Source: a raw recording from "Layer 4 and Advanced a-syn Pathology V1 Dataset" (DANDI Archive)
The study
Alpha-synuclein preformed fibrils, which seed Lewy-like aggregates, were injected into mouse primary visual cortex (V1), and neuronal calcium was imaged there in living mice months later. The file does not say whether this mouse got fibrils or was a control.

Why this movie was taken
It is one of many runs collected to follow layer 4 activity 3-6 months after injection; this is a spontaneous run at 3 months. It was not chosen for what it shows and may be uneventful. Two-photon imaging of a Scnn1a-Cre:GCaMP8s mouse; GCaMP8s, mainly in layer 4 excitatory neurons, brightens when they fire and does not label aggregates. Left: fluorescence, fixed contrast. Right: same field, dF/F above each pixel's 30th percentile in this clip, black 0% to white +51%; fine speckle is noise, embossed edges are tissue motion. The clip runs 0-59.6 s, 150 frames, 0.4 s apart, each averaging 4 raw frames (1203-1802 of 3000, 10 Hz), so brief events are blurred. Frames rigidly aligned and smoothed; bleaching not corrected. Scale not recorded; view may be rotated or mirrored.

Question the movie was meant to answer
What spontaneous calcium activity, if any, occurs in this field during the minute, where and when, and is it local or shared?

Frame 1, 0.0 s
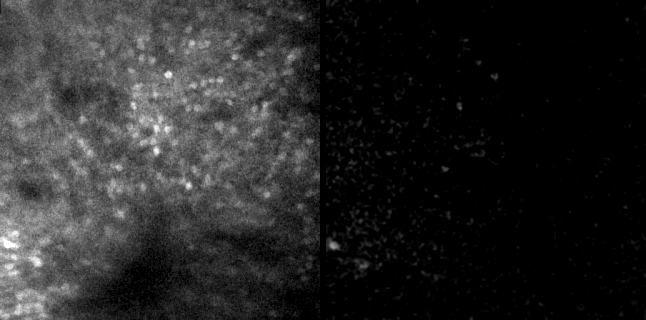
Layer 4 excitatory neurons of mouse V1 fill this field, packed as small round somata in a haze of their own dendrites and axons. These cells receive visual input from the thalamus, excite one another and pass signals mainly to layer 2/3, with local inhibition keeping their firing sparse. When one spikes, calcium enters through voltage-gated channels and GCaMP8s brightens, then dims as calcium is pumped out. Resting brightness also depends on expression and depth, so the bright somata, including a dense group at one edge of the field, are not necessarily the most active. The dark patches among them are probably blood vessels or the shadows of vessels above.

With no stimulus tied to this run, it asks whether cells fire alone or together. Seeded alpha-synuclein could alter that balance, but this mouse's treatment is unknown and aggregates are unlabelled.

At the start the network is quiet: nearly all somata sit near their own baseline. A few scattered soma-sized spots, plus one or two in the bright edge group, are weakly raised, consistent with slight activity or the tail of earlier firing in individual cells. One frame cannot separate that from noise or slight tissue motion, and no shared event is visible.

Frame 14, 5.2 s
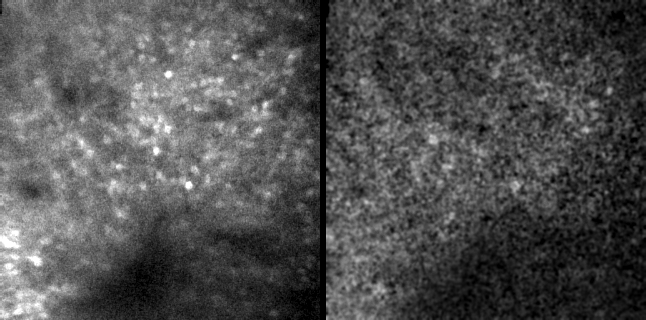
The layer 4 network shows isolated firing, then a single-frame shared rise. One soma in the bright edge group, already raised at the start, peaks near 0.8 s and is still active at 2.4 s, when its neighbour joins it. Both are back near baseline by 3.6 s, so that early signal was probably a real burst rather than noise. A soma near the centre, raised at 0.4 s, is clearest at 2.8-3.6 s while its surroundings are dark and shows again at 4.8 s, so it fires without any field-wide signal.

Around these cells, the haze of dendrites and axons rises at 2.4 s, mainly on the side of the edge group, and is gone by 2.8 s. At 5.2 s it jumps by about 10% across most of the field. Only a few somata stand out above it, including one bright cell near the dark shadowed region and a small cluster on the far side. This pattern could mean that many fibres receive common input, perhaps from thalamus or a change in arousal, while few local cells fire strongly. The unequal spread argues against light level alone, and soma contrast rises less than the haze, as diffuse signal from fibres would predict, though slight blurring could also hold it down.

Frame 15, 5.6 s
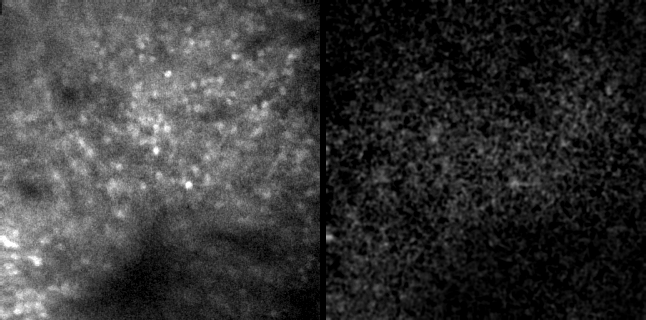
The shared rise ends almost as soon as it appeared: within one 0.4 s step the haze of dendrites and axons loses about three-quarters of its rise, and most somata that stood out lose their contrast. Two cells stay weakly raised, the one beside the shadowed region and one nearer the edge group, perhaps as calcium is still being cleared after a few spikes. The small cluster on the far side has largely faded.

GCaMP8s loses half its signal in about 0.2 s in fly visual neurons (PMC10060165), so a fall this fast is possible if the input was weak and brief. However, the somata dim together with the haze, almost in proportion, and keep the same pattern. That fits a shared change in the light collected from the tissue better than a shift of focus, and it weakens the reading of common input to many fibres. A spot at the extreme border of the edge group could be a firing cell or edge motion.

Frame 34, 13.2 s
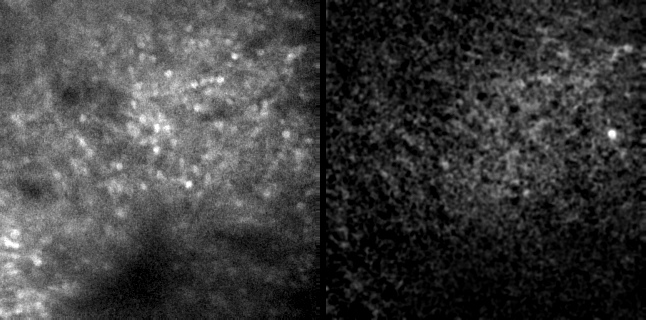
The network combines isolated firing in single cells with a shared signal that comes and goes. One soma far from the shadowed region switches on at 6.0 s, peaks at 6.4 s about 65% above its own baseline, and is still bright at 6.8 s while the surrounding haze of dendrites and axons is almost at baseline. It fades gradually and is only weakly raised by 8.0 s, the course expected of a burst of spikes followed by calcium clearance, with no need for a field-wide rise.

The haze rises across most of the field at 8.0 s, is gone by 8.8 s, returns more weakly at 9.2-10.0 s, mainly on the side away from the edge group, and is low at 10.8 and 12.0 s. At 13.2 s it returns, strongest from the centre toward that side, where one soma brightens strongly. Its clear appearance in raw fluorescence without similar changes in its neighbours supports real firing.

The repeated, differently placed rises keep shared input, perhaps tied to arousal, possible. However, at 13.2 s about a quarter of the somata lose contrast against their surroundings and the edge group changes appearance, so the tissue has probably moved in depth.

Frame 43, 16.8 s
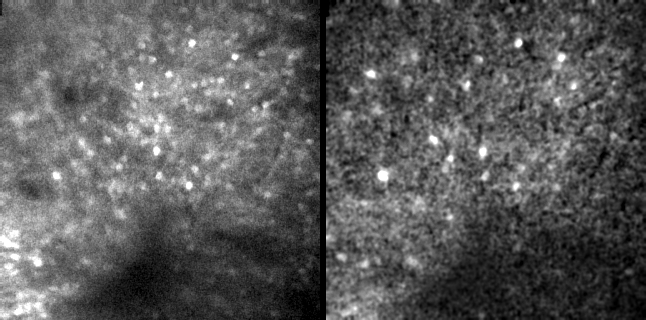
The layer 4 network moves into its most active state so far, with more excitatory cells firing on top of a shared rise. At 13.6 s the haze of dendrites and axons is strongest from the centre toward the far side, where a few somata join the already active cell; by 14.4 s it has spread more evenly. The far-side cell dips at 14.0 s and brightens further to 14.8 s, a second burst, then fades by 16.4 s. Different cells take turns: one near the centre stays active from 15.2 s, another beside a dark patch appears at 16.0 s and remains strong at 16.8 s, when about ten scattered somata stand out.

Somata lit for several frames while their neighbours stay dim are best explained by repeated spiking, not motion. Staggered onsets suggest that a broad rise in excitability, perhaps from arousal or thalamic input, lets individual cells fire at their own times rather than in one synchronous burst. Through 16.4 s a quarter to two-fifths of the somata are blurred or dimmed against their surroundings, and by 16.8 s they are largely sharp again. The tissue was therefore probably out of its usual focus for about three seconds, which makes the haze less certain than the somata.

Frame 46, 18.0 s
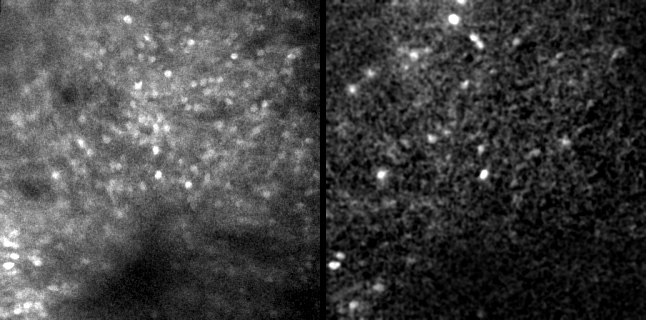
Firing passes to different layer 4 cells as the shared rise fades. The haze of dendrites and axons falls in steps over 1.2 s, unlike the one-frame collapse at 5.6 s. That pace fits weakening input and calcium clearance better than a single tissue jump, though a slow axial drift could look similar.

The central cell that was prominent at 16.8 s dims by 17.2 s, just as the soma next to it brightens, and that soma stays bright to 18.0 s. At the border opposite the large shadow, one soma and a touching pair become bright by 17.6 s; one of the pair was already raised at 17.2 s. Two cells in the edge group also switch on by 17.2 s and stay active. The cell beside the dark patch dims slowly, probably as spiking stops and calcium is cleared.

New, sustained activity against a falling haze shows that these cells do not simply follow the field-wide signal. Neighbours active together may share local input or excite one another, but 0.4 s steps cannot distinguish these.

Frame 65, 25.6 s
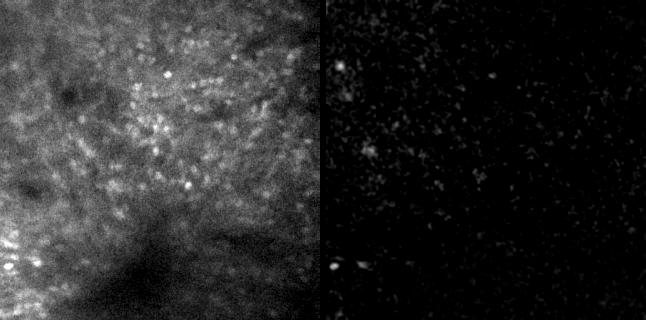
The layer 4 network settles back toward sparse, local firing after its most active spell. By 19.2 s the haze is near baseline and the cells lit at 18.0 s are dimming, as expected when spiking slows and calcium is cleared. The decline is uneven: at 20.4 s the border soma, one of the touching pair and the bright central cell are still weakly raised, and the latter two brighten again at 21.2-21.6 s.

Other cells then fire. At 21.2-22.0 s a soma beside a dark patch on the edge group's side brightens strongly, then dims through 24.4 s. Another, between the edge group and the large shadow, peaks at 22.0 s. In the edge group, one of the two neighbours active earlier is brighter at 21.2-21.6 s; the other rises from 22.0 s, overtakes it by about 23 s and stays raised to 25.6 s. The two overlap for about a second, so they take turns only loosely, but even adjacent cells are not simply driven together.

The haze rises on the edge group's side at 21.6-23.2 s, moves to the centre and far side at 24.4 s, and is gone by 25.6 s. The somata dim with it in that last fall and keep their shapes, so a shared change in collected light explains it better than a focal shift, while the earlier regional spread still fits input.

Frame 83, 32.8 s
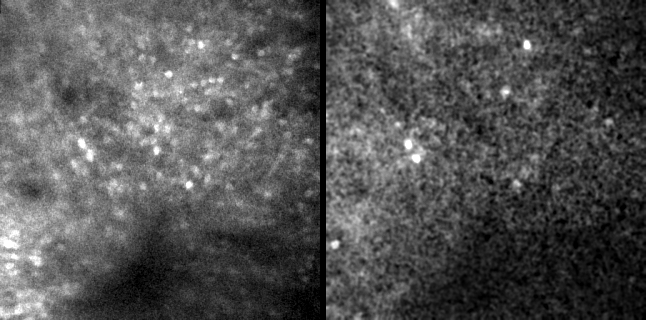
The layer 4 network stays nearly silent for about four seconds, then a few cells fire strongly as a shared rise returns. The two edge-group neighbours are both weakly raised at 26.8 s and back near baseline by 28.0 s. The haze of dendrites and axons rises briefly at 28.8 s and again at 30.4 s, is gone at 31.2 s, and is broadly raised at 32.8 s, strongest on the edge group's side and weakest over the large shadow.

Two adjacent somata between the dark patches show the clearest firing. One is weakly raised at 28.0-28.8 s and 30.4 s and fires strongly from 30.8 s; its neighbour follows at 31.2 s, while the haze is absent, and is the brighter at 31.6 s. Both are bright by 32.8 s, in raw fluorescence too. Local spiking therefore began before this latest rise, which may have recruited or strengthened it. The 0.4 s lag leaves room for either shared input or excitation from one cell to the other. An edge-group cell is lit from 31.2 s, and a soma far from the shadow switches on at 32.4 s, so widely separated cells are active together. Between 31.2 and 32.8 s the haze grows far more than soma contrast does, as expected of diffuse signal from fibres, though some somata look blurred by 32.8 s and motion may contribute.

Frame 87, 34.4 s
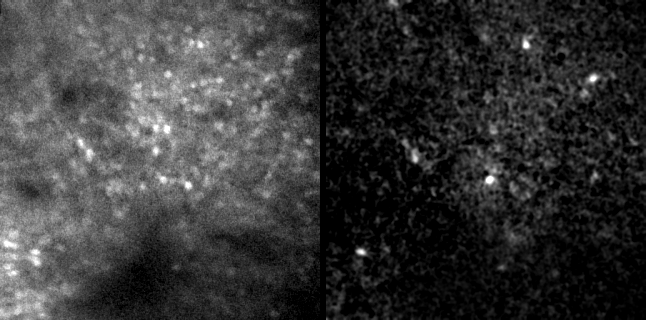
Firing passes to a different set of layer 4 cells as the shared rise contracts toward the centre and far side, then largely ends. The adjacent pair stays bright through 33.2 s and then dims unevenly: one is much weaker by 34.0 s, while its partner is still clearly raised at 34.4 s, as expected if spiking stopped and calcium is being cleared at different rates or from different loads.

Another edge-group cell switches on by 33.6 s, after the one active at 32.8 s faded. A soma beside the large shadow brightens at 34.0 s and is stronger at 34.4 s, in raw fluorescence too, as the haze falls; a far-side cell also strengthens. A soma within the shadow is raised from 33.6 s. The soma far from the shadow that was lit at 32.8 s stays bright throughout. These late onsets look like local firing.

The haze is less secure. Between 33.6 and 34.4 s about a quarter to a third of the somata lose contrast against their surroundings, as they did at 13.2-16.4 s. A focus shift therefore probably shaped this part of the rise and its contraction, more than the peak at 32.8-33.2 s.

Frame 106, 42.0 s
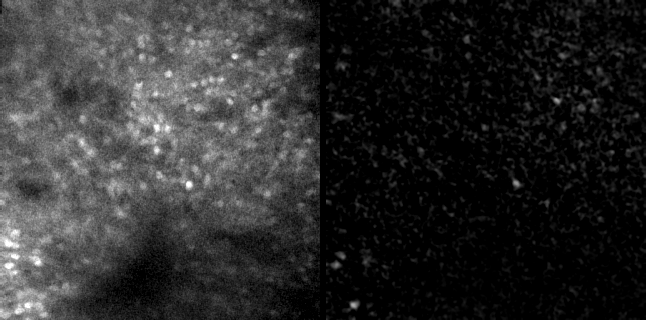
Firing in layer 4 becomes sparse again, while the shared signal keeps rising and falling without recruiting many cells. By 35.6 s the cells active at 34.4 s have dimmed, including the one beside the large shadow, as expected once spiking stops and calcium is cleared; the soma far from the shadow and the one within it stay weakly raised past 37 s.

The haze of dendrites and axons peaks at 38.4 s, is gone by 38.8 s, peaks higher at 40.8 s and is gone again by 41.2 s. Only a few somata exceed it. A cluster near a dark patch is raised at 38.0-38.4 s. One of the edge-group neighbours is bright at 38.4-39.2 s, clearest at 38.8 s when the haze has vanished. A neighbour of the earlier shadow-side cell switches on at 40.4 s, in raw fluorescence too, and is still weakly raised at 42.0 s after the haze has gone, so it probably fired. Another edge-group cell appears at 41.2-41.6 s.

Weak common input could produce a rise with so few cells responding: in layer 2/3 of mouse V1, fibre signals are shared over at least 200 µm while pairs of cells correlate far less (PMC5519560). Collapse within one frame is faster than any soma here has faded, however, so neural synchrony remains unproven.

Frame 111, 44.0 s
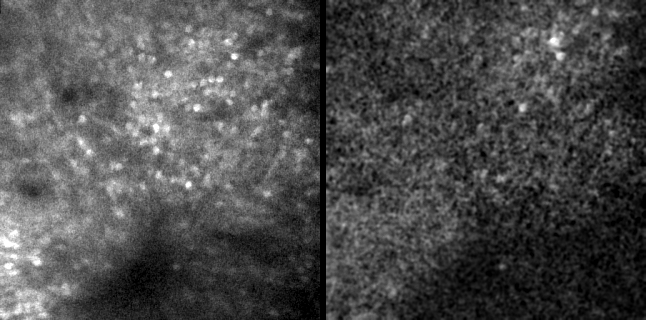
The layer 4 network moves from near silence to a renewed shared rise, and a small group of far-side cells fires within it. The shadow-side and edge-group cells still weakly raised at 42.0 s fade by 42.4-42.8 s, as expected once spiking stops and calcium is cleared.

The haze of dendrites and axons jumps across the field at 42.8 s. It falls first around the edge group, leaving the centre and far side raised at 43.2 s, and is broad again by 44.0 s. One far-side soma is bright at 43.6 s and brighter at 44.0 s, when a close neighbour joins it. Another soma nearer the centre gains on its surroundings from 42.8 s and is clearest at 44.0 s, in raw fluorescence too. This graded, staggered rise fits repeated spiking, perhaps under common excitatory drive. A cell within the large shadow is also weakly raised from 43.6 s.

Across the field the somata keep their outlines and gain about half as much as the haze does. That fits a mixture of diffuse signal from fibres and a shared change in collected light, and it makes a focus shift unlikely.

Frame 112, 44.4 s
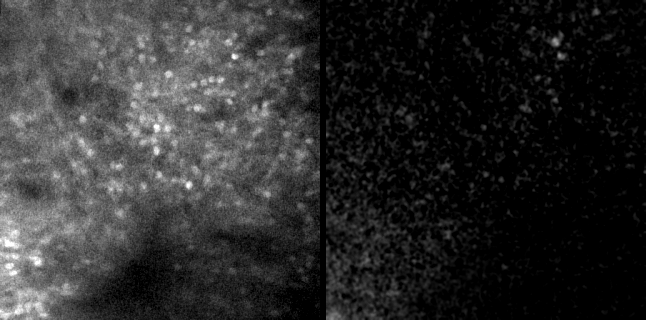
The shared rise collapses over most of the field within one 0.4 s step, while the two far-side layer 4 cells keep a signal of their own. Both somata look dimmer, but their contrast against their surroundings is unchanged, so the drop belongs to the haze around them. They are probably still firing, or calcium is being cleared only slowly.

The soma nearer the centre looks like a faint smear, yet it also keeps most of its contrast with its neighbours. Its rise as repeated spiking therefore still stands, though it is a weak signal.

Dendrites and axons on the edge group's side stay weakly raised, the reverse of 43.2 s, when that side fell first. Regional input could do this. Somata across the field dim along with the haze, by rather more than half as much, and keep their outlines, so the abrupt fall is better explained by a shared change in collected light added to a diffuse signal than by a shift of focus.

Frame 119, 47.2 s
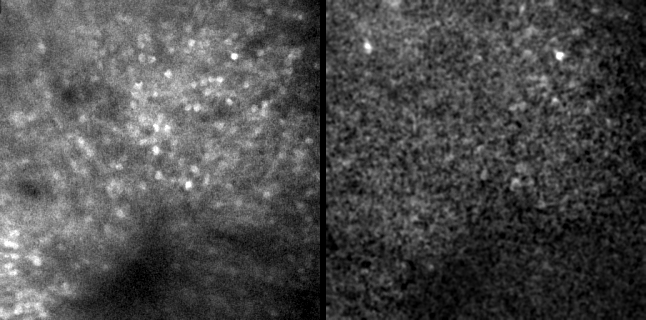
Layer 4 falls nearly silent, fires briefly in single cells, then enters another broad rise. The haze of dendrites and axons fades by 45.2 s, returns weakly at 45.6 s, strongest on the far side where both cells of the active pair are raised again, and is gone by 46.4 s. The first of that pair peaks at 46.0 s.

A soma between the centre and the far side switches on at 46.0 s, while the haze is falling. It still stands out against the dark field at 46.4 s and again at 46.8 s. By 47.2 s it hardly exceeds its surroundings, which fits about a second of spiking independent of any strong field-wide signal.

At 47.2 s the haze jumps across the field, weakest over the large shadow, and two widely separated somata stand out: one of the far-side pair and a previously quiet cell beyond the smaller dark patches. Shared excitatory input could link them. Soma contrast rises by a little more than half as much as the haze, so this jump looks like a mixture of diffuse signal from fibres and more collected light. The soma pattern does not change as a shift of focus would change it, so the newly visible cell probably fired.

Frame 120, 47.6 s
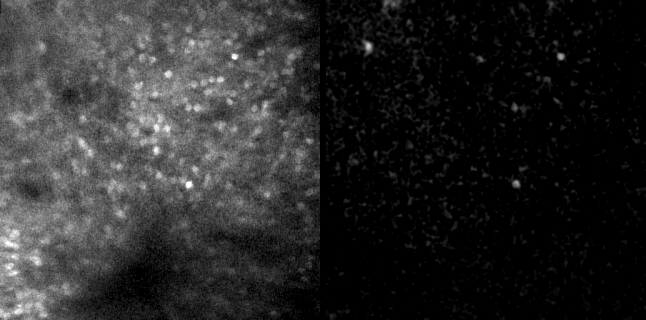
The shared rise collapses across nearly the whole field within 0.4 s, leaving a few layer 4 cells with signals of their own. The far-side cell and the one beyond the smaller dark patches both look dimmer, but they stand out from their surroundings at least as strongly as before. Their loss therefore belongs to the haze, and both are probably still firing.

A soma beside the large shadow changes from a diffuse, uneven patch to a compact signal and brightens slightly in raw fluorescence. It may be firing, but one frame is too little to be sure. The other somata keep their outlines and dim less than half as much as the haze, so the fall looks like a mixture of fading diffuse signal and less collected light rather than a return of focus. Weak haze remains around the smaller dark patches, too faint to show regional input.

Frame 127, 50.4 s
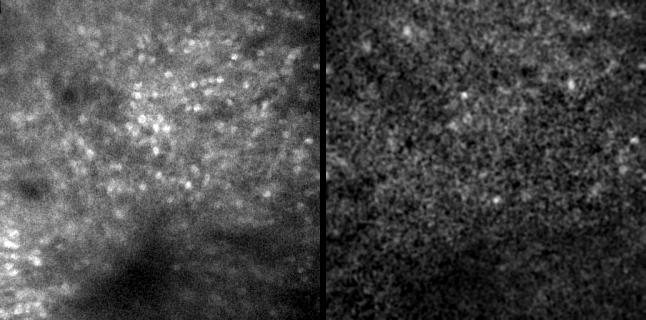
Layer 4 passes through two more shared rises, with sustained firing in one cell and weaker activity in small groups. The cell beyond the smaller dark patches stays raised throughout, standing out even when the haze of dendrites and axons is low at 48.8 and 49.2 s. This strengthens the case for repeated spiking there. The soma beside the large shadow loses most of its signal by 48.0 s, which fits brief firing.

The haze builds from 48.0 s, peaks on the far side at 48.4 s and collapses by 48.8 s. About six somata prominent there at 48.4 s remain faintly raised after the collapse, then mostly fade by 49.6 s, as expected of cells firing weakly together and then clearing calcium.

Two other somata, one on the far side and one near the large shadow, emerge by 49.6-50.0 s and brighten as the haze spreads at 50.4 s, when a central cell joins them. Their signals begin before the haze does, so common excitatory drive may have recruited them, but the haze itself also contains a shared change in collected light, since quiet somata brighten with it.

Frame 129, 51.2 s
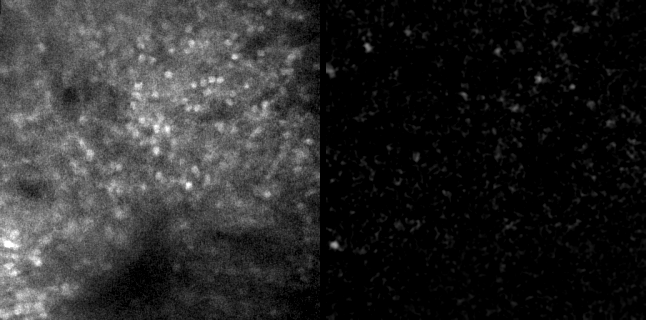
The shared rise drains away in two steps, and layer 4 returns to near silence with only a few cells still signalling. The haze of dendrites and axons falls by 50.8 s and is gone by 51.2 s. The soma near the large shadow fades with it, as expected if weak common drive ended. The far-side soma keeps its contrast through 50.8 s and is still weakly raised at 51.2 s, so it does not simply follow the haze.

The central cell brightens further against its surroundings at 50.8 s, while the haze around it drops, which supports its own spiking. It loses about half of that contrast by 51.2 s, a rate fitting calcium clearance after a short burst; the fall of the haze makes it look more complete.

One edge-group cell switches on at 50.8 s and is still raised at 51.2 s, after the haze has gone. It occupies the place of the soma that was active in the first seconds and again near 31-33 s, so this is probably local firing by a recurrent cell. The cell beyond the smaller dark patches also remains weakly raised.

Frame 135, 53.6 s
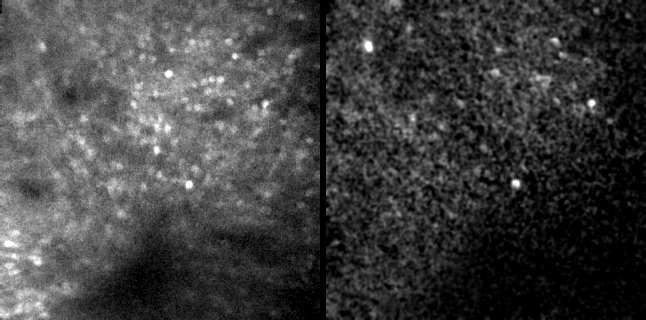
One layer 4 cell ramps up its firing while a shared rise slowly builds. The soma beyond the smaller dark patches, the same cell active since 47.2 s, has never returned to baseline: it holds a steady signal through 52.4 s, when the haze of dendrites and axons is low, then nearly doubles it by 53.6 s. A climb lasting over a second fits repeated spiking, with calcium entering faster than it is cleared. The edge-group cell still raised at 51.2 s fades by 53.2 s, so the two are not driven together.

The haze starts around the edge group at 51.6-52.0 s, weakens at 52.4 s, then spreads through the centre by 53.2-53.6 s, sparing much of the large shadow. At 53.6 s a shadow-side soma switches on and a far-side cell, raised before, brightens sharply; both are brighter in raw fluorescence. The gradual, regional spread fits growing common drive recruiting a few cells. A small sideways shift at 53.6 s embosses some edges, but few somata lose contrast, so it does not explain these two cells.

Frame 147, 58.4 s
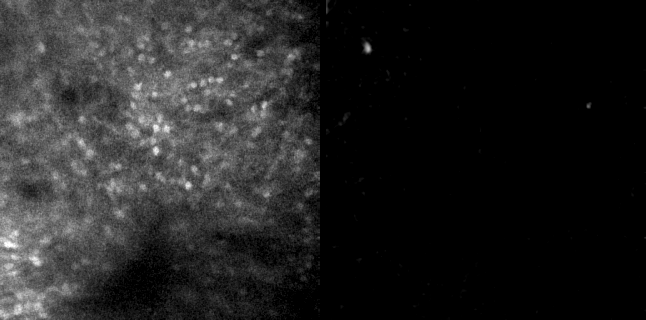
Layer 4 firing passes from the cells lit at 53.6 s to others as the shared rise peaks by 54.4 s and then breaks up. The shadow-side soma stays bright at 54.4 s but is nearly gone by 55.2 s, when the far-side cell is also dimming, as expected once spiking stops. The border soma opposite the shadow, which had dominated at 18.0 s, fires again at 54.4-55.2 s. A central cell brightens to 55.2 s; by 56.0 s a nearby soma is bright instead, also in raw fluorescence, while the haze there is modest. Its slow fade through 57.6 s fits a burst followed by calcium clearance.

The cell beyond the smaller dark patches weakens by 55.2 s, brightens again at 57.6 s and remains raised at 58.4 s, suggesting renewed spiking. The haze shifts from the edge group's side at 56.0 s toward the centre and far side at 56.8 s, so any common drive is regional.

At 58.4 s almost everything, even the shadow, falls below baseline. Somata dim with their surroundings and keep their sharpness, which points to lost light rather than network silence or a focus change.

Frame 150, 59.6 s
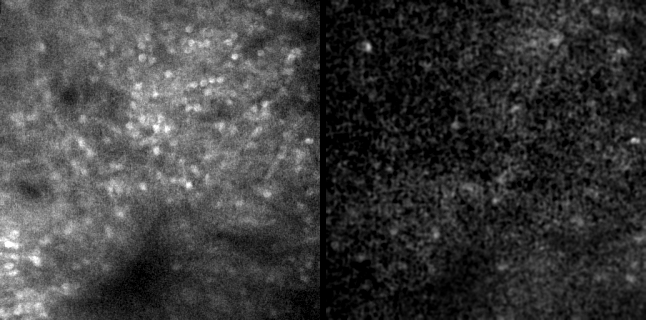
Layer 4 emerges from the field-wide dimming with little strong firing. The haze of dendrites and axons stays below baseline at 58.8 s, then recovers by 59.2 s and further by 59.6 s, furthest on the far side and least around the smaller dark patches. Somata keep their places and sharpness and regain contrast nearly in step with the haze, so restored light is the likeliest cause, though returning input to many fibres could add to it.

The cell beyond the smaller dark patches loses contrast from 59.2 s while its surroundings brighten, as expected if spiking has weakened and calcium is being cleared. A soma at the far-side border emerges at 59.2 s and is brighter by 59.6 s, in raw fluorescence too, so it probably fires, although motion at the border could mimic this.

Over the minute, spontaneous firing was mostly sparse and staggered between individual cells. Shared rises recurred, but changes in collected light and spells of displaced focus leave their neural share unresolved, and nothing here reveals the mouse's treatment.

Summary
Layer 4 excitatory neurons relay thalamic input through local circuits, and GCaMP8s brightens as their spikes let calcium in. Here single somata fired sparsely and at staggered times, on a haze of dendrites and axons that rose and fell. After isolated firing, including one soma that burst at 6.0-8.0 s with little haze around it, the most active spell ran from 13.2 to 18.0 s. About ten scattered cells stood out at 16.8 s, and others, including edge-group neighbours and a bright central cell, were lit at 18.0 s as the haze fell. They dimmed over several seconds, as expected once spiking slows and calcium is cleared, and some brightened again at 21-22 s.

Smaller groups fired at 30.8-35, 43.6-46.8 and 53.2-56.8 s, and one cell stayed raised from 47.2 s to the end. Broad rises recurred, for example at 5.2, 40.8, 42.8, 47.2 and 50.4 s, often with few strongly active somata, and some collapsed within 0.4 s. The field dimmed at 58.4 s and recovered by 59.6 s, probably through lost and restored light.

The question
The movie answers this partly. Local firing is clear: somata brightened above their neighbours for several frames, in raw fluorescence too, across the field. The best examples are the lone soma at 6.0-8.0 s, the cells at 16.8-18.0 s, the adjacent pair at 30.8-34.0 s, and the cell that ramped up to 53.6 s. Some distant cells were active together, as at 18.0 and 32.8 s, but their onsets were usually staggered, and I saw no strong synchronous burst of somata.

Whether the haze is shared neural activity is unresolved. Diffuse fibre signal should leave the contrast of quiet somata unchanged, a change in light should scale it equally, and defocus should lower it. In most fast rises and falls soma contrast changed about half as much as the haze, with soma outlines kept, so collected light and diffuse signal are probably mixed. The rise at 31.2-33.2 s, where contrast grew far less than the haze, is the best candidate for real fibre activity, though some blurring may contribute. Focus was probably displaced at 13.2-16.4 and 33.6-34.4 s. Treatment effects cannot be judged.

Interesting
1. A few cells recur. A soma far from the shadow fires at 6.0-8.0 s and again at 17.2-18.4 s, a border soma at 17.2-20 and 54.4-55.2 s, and an edge-group soma in the first seconds, at 31-33 s and at 50.8 s. They may be unusually excitable or strongly driven. I am fairly sure for the first two, less for the edge cell in its crowded group. Rank event rates across longer runs and sessions, correcting for focus and baseline brightness.

2. The edge-group neighbours are both lit at 18.0 s but take turns, with about a second of overlap, between 21.2 and 23.6 s; in the adjacent pair, one cell leads the other by about 0.4 s at 30.8 s. Shared input may vary, or local excitation or inhibition may shape the order. Confidence in the sequence is moderate, in any mechanism low. Use faster imaging, then stimulate one cell optically while recording the other.

3. The haze moves regionally, from the edge group's side at 56.0 s to the centre and far side at 56.8 s. This could be travelling or patchy input linked to arousal. Confidence is low because uneven light or tissue tilt could mimic it. Image a calcium-insensitive fluorophore simultaneously, and track pupil and running.

